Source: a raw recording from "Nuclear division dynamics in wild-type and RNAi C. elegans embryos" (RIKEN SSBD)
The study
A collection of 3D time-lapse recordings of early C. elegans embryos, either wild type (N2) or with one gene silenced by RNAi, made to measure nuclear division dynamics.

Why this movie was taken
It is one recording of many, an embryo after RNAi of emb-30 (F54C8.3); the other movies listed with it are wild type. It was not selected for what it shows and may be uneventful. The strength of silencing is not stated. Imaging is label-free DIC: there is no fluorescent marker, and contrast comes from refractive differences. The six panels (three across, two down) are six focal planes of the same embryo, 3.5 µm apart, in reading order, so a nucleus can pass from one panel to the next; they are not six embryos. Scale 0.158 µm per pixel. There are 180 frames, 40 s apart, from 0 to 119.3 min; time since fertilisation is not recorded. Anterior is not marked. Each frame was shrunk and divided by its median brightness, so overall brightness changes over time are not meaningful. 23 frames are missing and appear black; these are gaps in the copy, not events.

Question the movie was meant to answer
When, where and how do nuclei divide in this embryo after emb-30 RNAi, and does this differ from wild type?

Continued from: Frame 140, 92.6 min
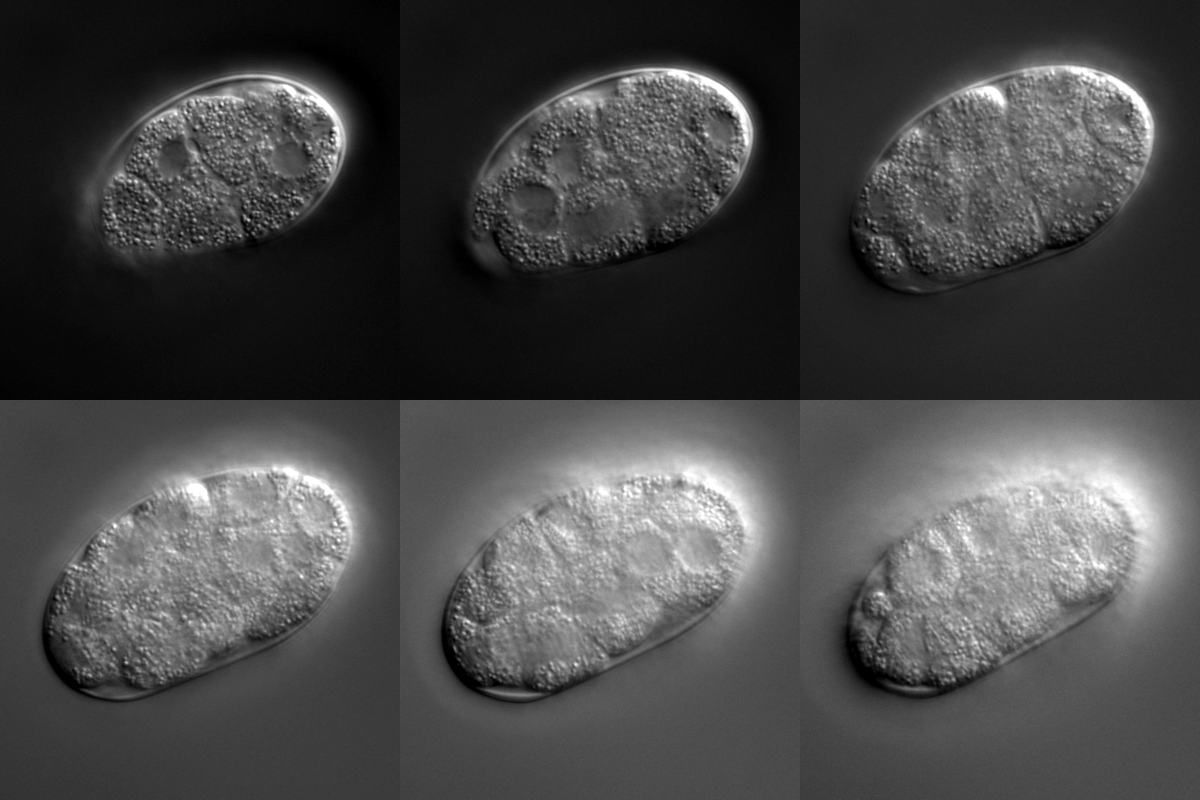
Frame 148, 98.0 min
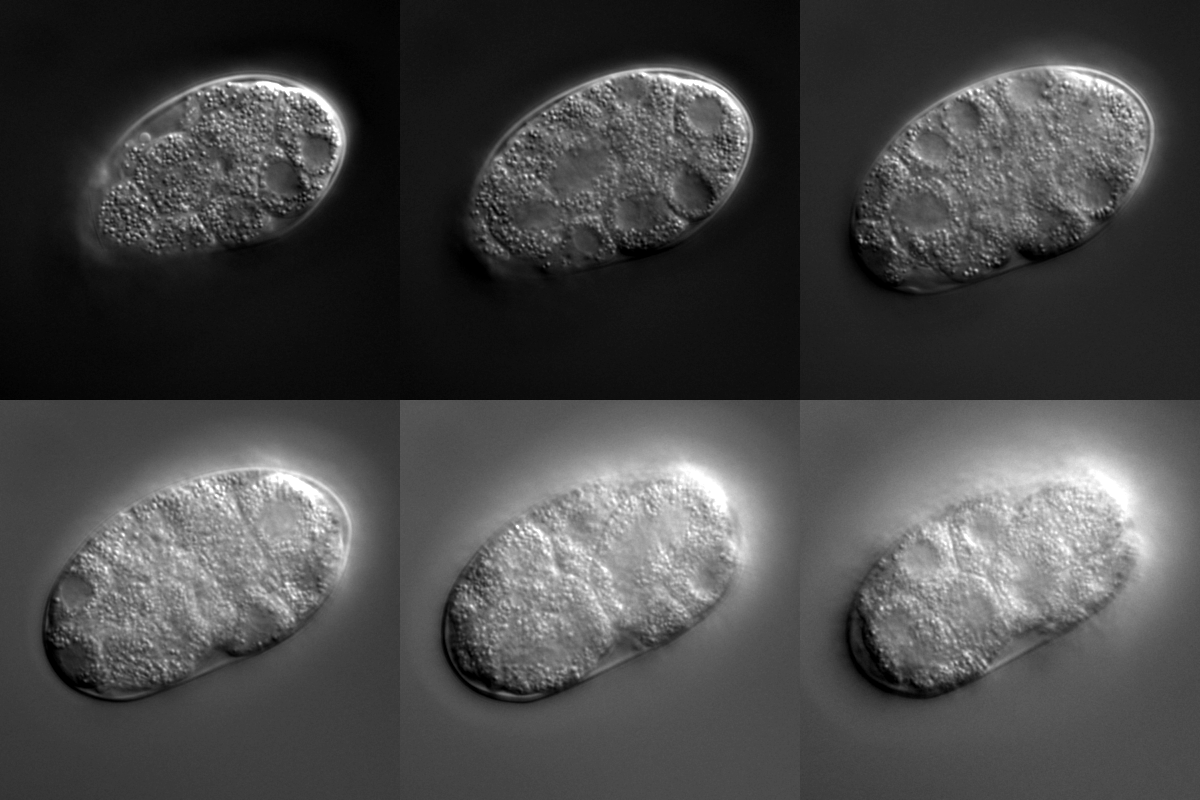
The undivided E cell is now visibly binucleate. From 93.3 to 95.3 min two smooth nuclei lie pressed together in one shallow posterior cell, meeting along a straight partition with no cell boundary between them. E therefore left its long mitosis without separating its nuclei into two cells: chromosomes may have parted too little, or cytokinesis may have failed. A surface cleft and granular cytoplasm without a visible nucleus lie just in front of the pair, so a late furrow that left both nuclei on one side is also possible.

The shallow AB pair finishes its fourth-round mitosis slightly behind the deep AB cells. From about 94.0–94.6 a cleft cuts the adjoining flank, by 95.3 rounded cells bulge along it, and by 98.0 cells there have nuclei. Nuclear loss to first cleavage took roughly 5–9 min, which allows a short delay but not an arrest. Crisp nuclei at the anterior tip and in the deepest plane show the deep AB daughters back in interphase.

The MS nuclei sink about one plane while nuclei on the opposite flank and at the posterior end rise, which favours renewed rolling over focus drift. The deep C pair is lost as a crisp pair after 93.3, and one MS daughter's nucleus is broad and hazy by 98.0, perhaps nearing mitosis.

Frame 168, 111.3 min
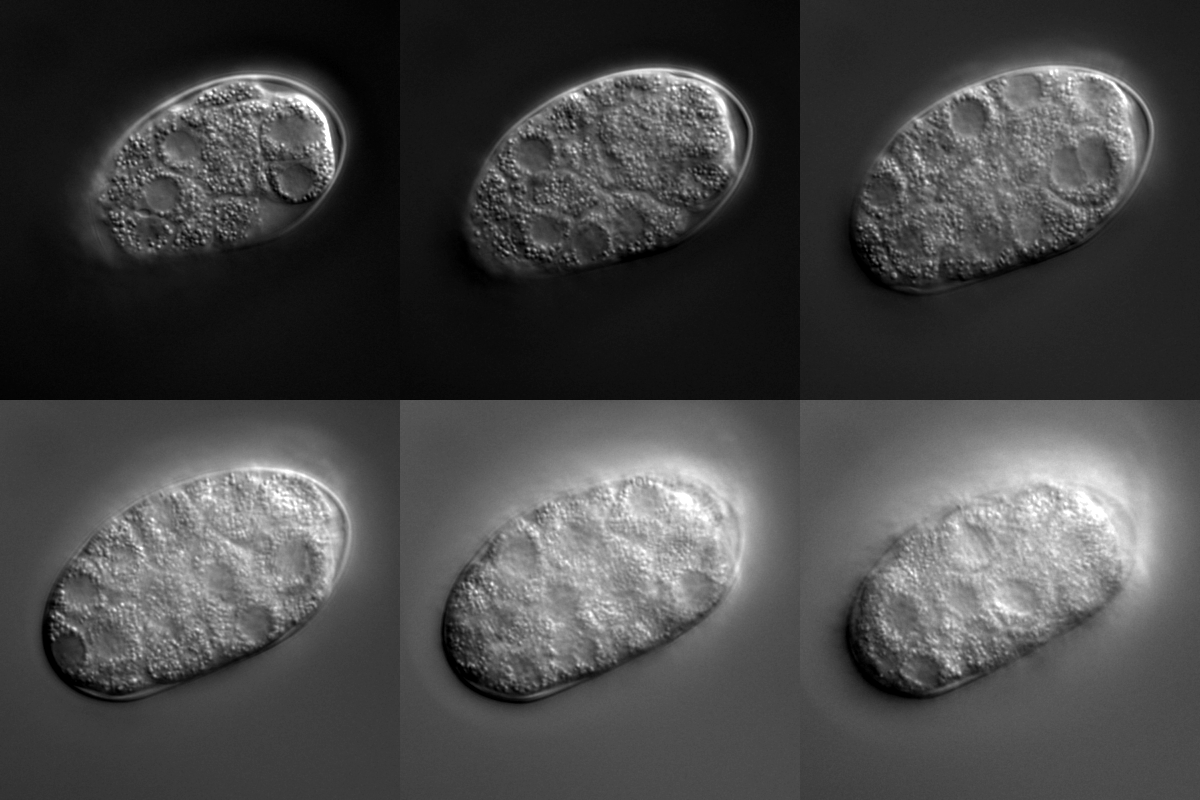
The embryo is completing another wave of division, in the MS and C lineages, while most AB daughters appear to remain in interphase and E stays undivided. The hazy MS-daughter nucleus is still a broad clearing at 100.0 min. By 102.6 the clearing has shrunk and a rounded cell stands out in the shallowest plane, and by 111.3 several smaller, crisp nuclei occupy that region. About 5 min from haziness to a separate cell shows that the MS daughters exit mitosis promptly, so their mother's 12 min delay was not inherited. A broad clearing in the deep posterior planes gives way to a sharply outlined rounded cell by 104.6, probably a C-lineage division.

The E cell has moved inward: its nuclei, in the shallowest plane at 95 min, lie in the third by about 104. From 107.3 they are again seen as a pair joined along a straight partition in one cell, together about 10 µm across, against about 6 µm for neighbouring nuclei. Two small shallow cells, probably P3's daughters, cover it as a gap opens under the eggshell. In wild type E divides first, and Ea and Ep ingress at the 26-cell stage (PMC4152275). Undivided E may be ingressing on the same programme, or rolling and packing may carry it inward.

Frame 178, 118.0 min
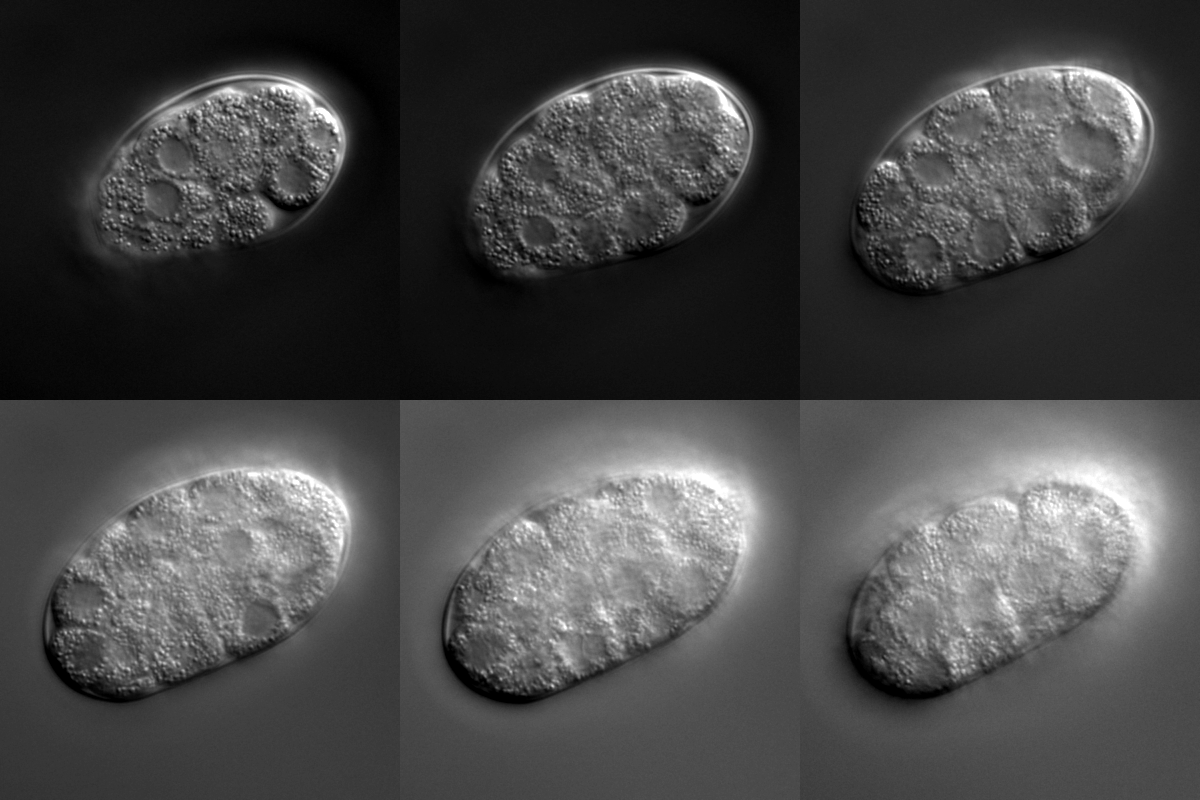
E's paired nuclei have become one large nuclear profile. The partition between them is still straight and clear at 116.0 min but absent from 117.3, leaving a single smooth nucleus of roughly 10 µm in the third plane. Apposed nuclei might have fused or joined as the cell nears its next mitosis, though turning of the pair could also hide the partition. If they did join, E would carry a doubled genome, which DNA labelling could test.

Deep and anterior cells, probably AB, seem to be nearing the lineage's fifth round. Several nuclei distinct in the deepest plane at 111.3 are hazy by 118.0, a cleft sharpens between two bulging deep cells from 114.6, and a small gap opens under the anterior eggshell. Mitotic rounding would explain these together, about 30 min after the previous deep-cell envelope losses, although nuclei leaving focus could contribute. No new daughter pair is resolved, so this mitosis cannot test for metaphase delay.

The posterior gap persists to about 116.0 and has largely closed by 118.0. A flank cell beside it bulges from 114.6, its large nucleus less defined by 118.0. One small superficial posterior cell, probably a P3 daughter, keeps a crisp nucleus above E.

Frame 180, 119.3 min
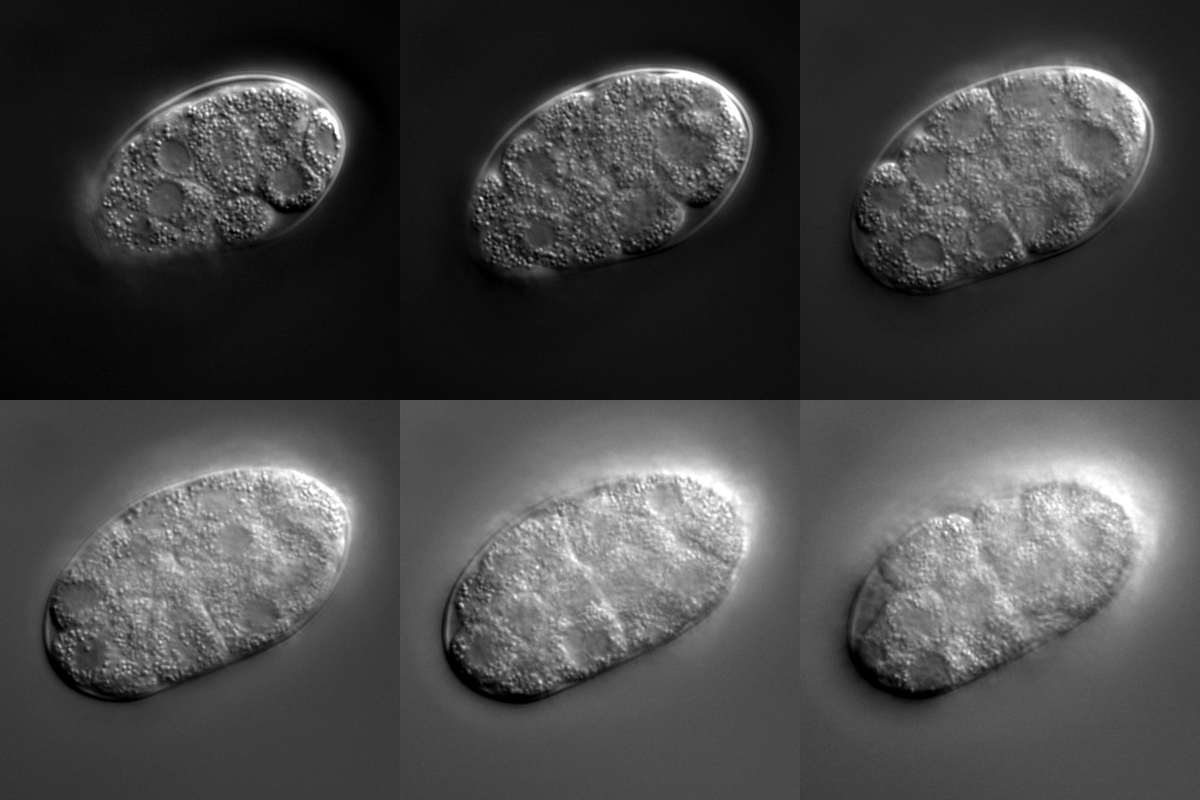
The deep anterior cells are probably rounding into the fifth AB mitosis, but the recording stops before they divide. By 119.3 min their outlines bulge away from the eggshell in the deepest plane, widening the anterior gap, and an oblique boundary now sharply separates them from the posterior cells in the fifth plane. Rising cortical tension at mitotic entry would do this in about a minute, although a small shift in depth could sharpen the same borders. One deep anterior nucleus is clearer at 118.6 than at 118.0, so some haziness I called premitotic was probably defocus. A deep posterior nucleus in the fourth plane fades, while several shallow nuclei stay crisp, so the cells are not all entering mitosis together. E's single oversized nucleus is still intact.

No new daughter pair is resolved, so this round adds no metaphase timing. Across the movie, emb-30 RNAi left enough probable APC activity for four AB rounds without arrest, but MS was delayed and E spent about 27 min in mitosis and emerged binucleate. The defect is thus selective and appears late, as expected if APC activity is only partly reduced and some cells fall short.

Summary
The zygote and its descendants alternate DNA replication with mitosis. APC activity normally triggers each anaphase and exit, while polarity sets unequal division and lineage timing.

Here the zygote lost its pronuclear outlines by 2.7 min and made two unequal cells by 8.0. AB lost its nucleus at 18–20 min and divided just before P1, giving four cells by 26–28 min. ABa, ABp and EMS entered mitosis together at 37–39 min and divided by 42–46, and P2 at 48–50, giving about eight cells. The four AB granddaughters entered mitosis at 56–58 min and had nuclei by 66–68. MS and E lost their nuclei at 62–63: MS cleaved only at about 75–77, and E did not visibly divide, rebuilding two adjoining nuclei in one cell by 91–95. C divided at about 72 and P3 at about 77. AB cells divided again at about 91–98 min, and MS daughters and the C lineage at 100–105. Deep anterior cells were perhaps rounding for another mitosis at the end. Lineage names after the four-cell stage are inferred from position, spindle axis and timing.

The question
The movie answers this largely. Through the eight-cell stage and in all AB rounds, nuclear loss to first cleavage took about 3–6 min (up to 9 in the shallow AB pair), with lineage order and early asymmetry like wild type. Strong APC/C RNAi arrests embryos in meiosis I, and weak RNAi, including of emb-30, can disturb polarity (PMC1847674); neither happened here, so silencing was probably partial. The clear abnormality is late and local: a roughly 12 min hold in MS and about 27 min in E, which ended binucleate. Cycles were also slower than in three wild-type recordings of this set: zygote-to-AB and AB-to-ABa/ABp intervals of about 17 and 19 min, against roughly 15 and 14–17, and fewer nuclei by mid-movie. That wild-type dating is approximate and temperature is not stated, so slowness alone is weak evidence, and chromosomes are not visible.

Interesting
1. E stayed in mitosis for about 27 min and emerged with two nuclei pressed together, seen at 93–95 and again at 107–116 min, then one large nuclear profile of about 10 µm from 117. Partial APC loss could delay anaphase until E exits mitosis without proper segregation or cytokinesis. I am confident of the binucleate cell, fairly confident that it is E, and unsure of the mechanism; a late furrow leaving both nuclei on one side is possible. Histone, tubulin and membrane markers with lineage tracing, with and without spindle-checkpoint loss, would test it.

2. MS and E were held while AB cells, C and P3 in the same embryo were not. EMS had shown at most a small excess (about 6 min). Different residual APC, cyclin or checkpoint levels between lineages could explain this. I am fairly sure of the difference, not its cause. Repeats and lineage-resolved cyclin B reporters would test it.

3. The E cell moved from the shallowest to the third plane between about 95 and 104 min without dividing. It may ingress on the normal gastrulation programme, as Ea and Ep do at the 26-cell stage (PMC4152275), which would mean that ingression does not require E's division. Confidence is low, because the embryo also rolls about its long axis, notably at 52.7–54.0 min. Myosin and membrane markers plus eggshell landmarks would separate these.

